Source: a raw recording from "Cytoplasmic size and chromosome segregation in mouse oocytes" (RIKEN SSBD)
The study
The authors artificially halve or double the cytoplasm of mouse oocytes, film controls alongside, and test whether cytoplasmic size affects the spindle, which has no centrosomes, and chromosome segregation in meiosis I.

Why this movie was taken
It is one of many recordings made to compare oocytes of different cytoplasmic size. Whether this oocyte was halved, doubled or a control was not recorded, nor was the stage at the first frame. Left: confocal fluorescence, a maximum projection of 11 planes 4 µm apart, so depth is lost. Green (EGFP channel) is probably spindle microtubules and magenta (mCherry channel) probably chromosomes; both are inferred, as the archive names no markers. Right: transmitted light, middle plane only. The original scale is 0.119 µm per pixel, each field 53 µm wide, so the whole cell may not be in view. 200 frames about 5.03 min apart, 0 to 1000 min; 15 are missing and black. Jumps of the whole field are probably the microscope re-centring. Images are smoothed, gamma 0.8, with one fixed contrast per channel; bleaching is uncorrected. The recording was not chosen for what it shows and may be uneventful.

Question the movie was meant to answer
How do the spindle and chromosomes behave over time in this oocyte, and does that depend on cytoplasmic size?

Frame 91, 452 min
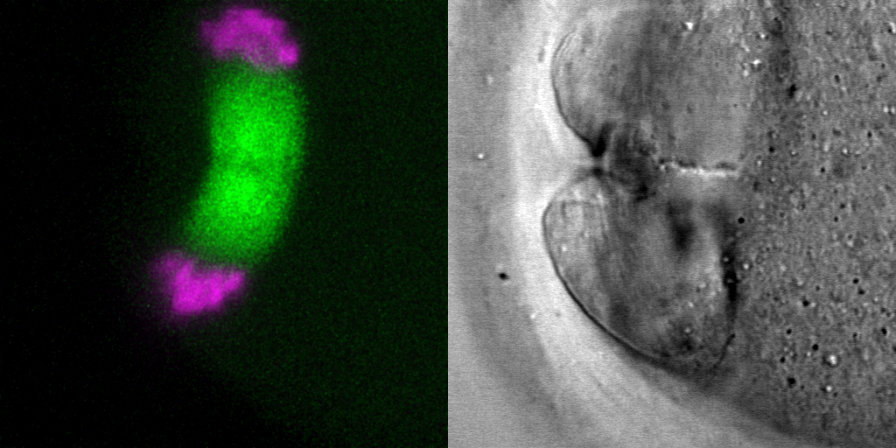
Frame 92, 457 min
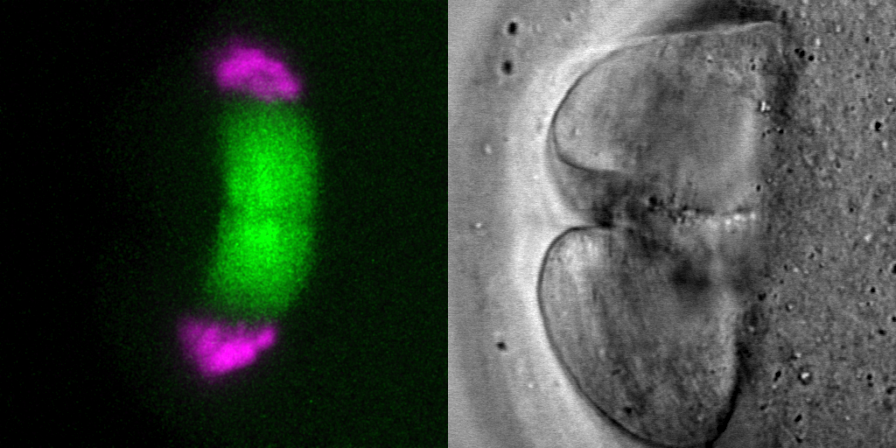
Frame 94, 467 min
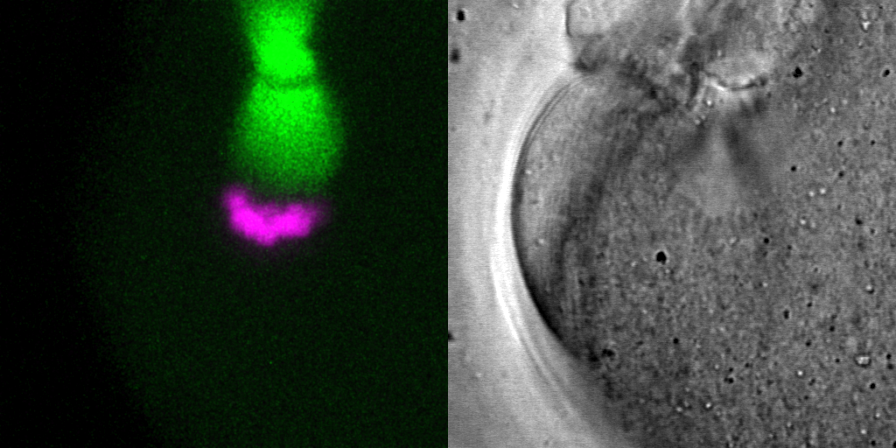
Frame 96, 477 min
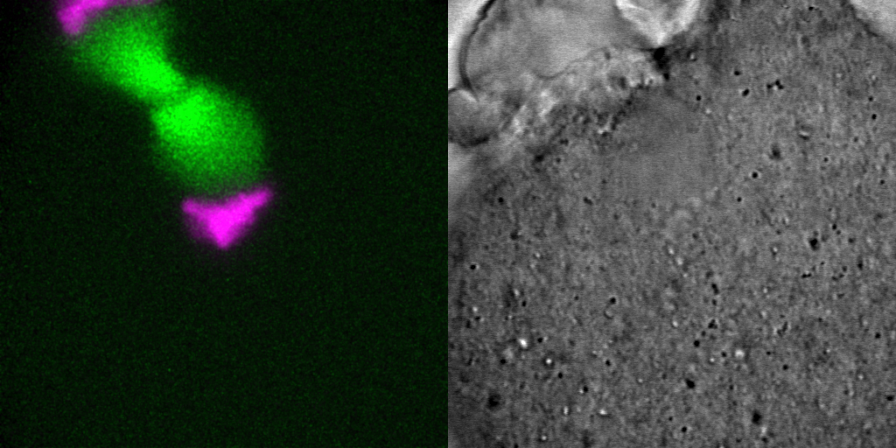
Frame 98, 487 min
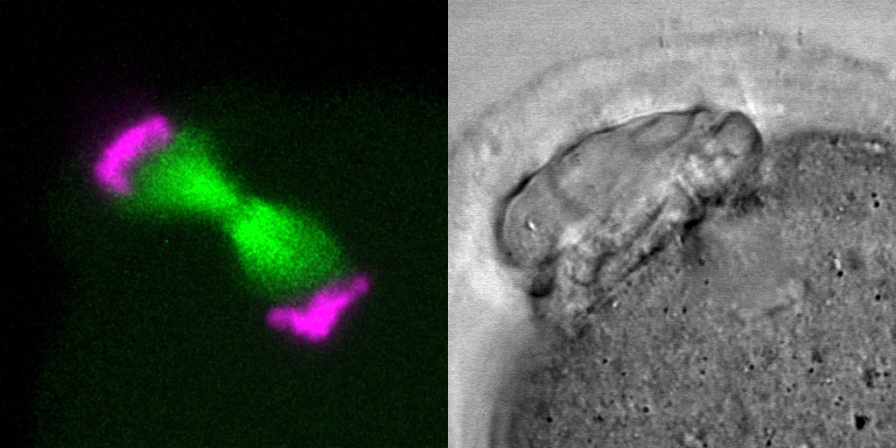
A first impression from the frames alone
Anaphase I starts parallel to the cortex and raises two bulges; one wins as the spindle rotates. Seen: homologues separate with the spindle parallel to the cell edge. Each set raises a clear, granule-poor lobe with a furrow opposite the midzone. The spindle bends with both ends toward the cortex. Within about 10 min, granules refill one lobe and its chromosomes sink inward; by 477 min the other lobe is the polar body. Known: mouse MII spindles rotate this way, whereas MI spindles usually migrate pole-first. Inference: two near-equal Ran-driven actin caps compete, and a small imbalance plus furrow contraction is amplified. This would be a rescue route that keeps division unequal when MI migration has not oriented the spindle. Whether altered cytoplasmic size promotes it is unknown.

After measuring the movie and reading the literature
First egg division raises two bulges, keeps one
In one mouse egg cell the first division began with the spindle lying along the cell edge and pushed up two similar bulges, one of which collapsed while the spindle swung round and the other became the small discarded cell, as is already well described for the second division.

What could not be tested comes first. There is no 3D data, no actin or GTPase marker and no recorded treatment, so cause and any link to cytoplasmic size are open. The one replicate speaks against a general rule: in a second oocyte the metaphase I spindle was also parallel in projection (0-10 degrees, frames 76-93), yet a single protrusion is seen, though its spindle foreshortened before anaphase. Two bulges with rotation therefore occur in 1 of 2 anaphase I events in four movies.

In the main oocyte the event is real. It began with a germinal vesicle and formed one polar body, so this is meiosis I. The spindle reached the periphery but lay along it, mostly 3-34 degrees from the edge for about two hours and 4-9 degrees in early anaphase. Homologues separated to 32.6 um by frame 92. A one-sided furrow appeared at frame 88, and two outlined lobes stood on either side of it at frames 89-92, with a chromosome set within each in projection. Then the lower lobe gained granules (15 to 37 spots per 100 um2; reference about 60), its chromosomes moved from 5.8 to about 25 um from the projected edge, and the axis turned to 55-90 degrees. The upper lobe became the first polar body.

Some measurements cut against parts of the first reading. The upper lobe was less clear of granules than the lower by spot count (22-35 against 9-17, frames 87-92). The set nearer the cortex at frames 88-91 was the one retained, whereas in meiosis II the extruded set is usually nearer. Chromosome signal did not clearly differ. Amplification of an initial imbalance is thus unsupported here, not disproved.

Could the data format make it? The projection removes depth, so a tilt could have decided the winner, and edge distances are projected. Transmitted light is one plane, so lobe volume is unknown. Frame 86 is missing and the field re-centres, but angles are taken to the local edge. None of these would create two lobes with opposite fates.

Best reading: the rotation sequence known for anaphase II (PMC8448345) took place in meiosis I, in this oocyte. The rescue idea is already published: PMC6168559 reports cortical, non-perpendicular meiosis I spindles that still divide unequally when one pole anchors and protrudes, and cites parallel spindles that rotate. What is left as new is one live example of two competing lobes in meiosis I. The source paper's full text was not available; its abstract does not mention this.

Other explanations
1) Winner already set by a depth tilt, one pole closer in 3D at onset: about 35%, can coexist with the main reading. For: depth is lost, and the winner was nearer at f87. Against: order reversed at f88-91; projected separation was at its largest, about 33 um, while the axis was still parallel (f92-93) and about 30 um after turning, which argues against a steep tilt then, though the true length is unknown.
2) Spindle/formin-driven push at each pole (PMC6168559) rather than chromosome-signalled caps: about 35% as the driver. The movie cannot separate them.
3) Second lobe is a fold of the same protrusion or an optical effect of the single transmitted plane: about 8%. Against: two outlines with a furrow between them and a chromosome set within each in projection; only one refills.
4) Whole-cell rotation or stage re-centring: about 5%. Against: angle is taken to the local edge, and the lower set moves about 20 um inward while the upper set ends in the polar body.

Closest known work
Nearest: PMC6168559 (opened, long passages). Same: mouse anaphase I; non-perpendicular cortical spindles furrow early and one-sidedly, and migration/protrusion gives extreme asymmetry when one pole becomes anchored (n=13, Fig. 8f). Differs: the passages describe one protruding pole, not two lobes with one collapsing. It cites Elbaz 2010 (not opened) among findings of a parallel MI spindle that rotates through 90 degrees.
PMC8448345 (opened, passages). Same sequence of furrow, two protrusions, rotation and collapse, with an instability model; differs in being anaphase II after activation. The extruded set tended to be nearer the cortex before rotation (76.4% bias).
PMC3179692 (opened, passages): MII cap protrusion, unilateral furrow, rotation.
PMC3690527 (opened, passages): two Cdc42-GTP protrusions in anaphase II; a cap and one PB1 protrusion in MI.
PMC9993042 (opened, passages): MI cortical actin restricted to the pole-proximal region.
PMC7341875 (opened, keyword search, no match).
Left as new: one live example of two competing lobes in meiosis I.

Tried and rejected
Local standard deviation of transmitted light: weak separation, replaced by spot density, which itself shows the upper lobe less clear than the lower. Two-cluster fits in metaphase and at f94-95 (one set out of view): meaningless, not used. Fitted cell radius as a guide to halved/doubled: unstable in the main movie (24-49 um), 27-35 um at f76-103 in L26 and lower after, because only an arc is in view; treatment not assigned. Angles in L26 from f96 (foreshortened spindle) and main-movie angles before f52: not relied on. Unequal chromosome signal as a predictor of the winner: no clear difference.

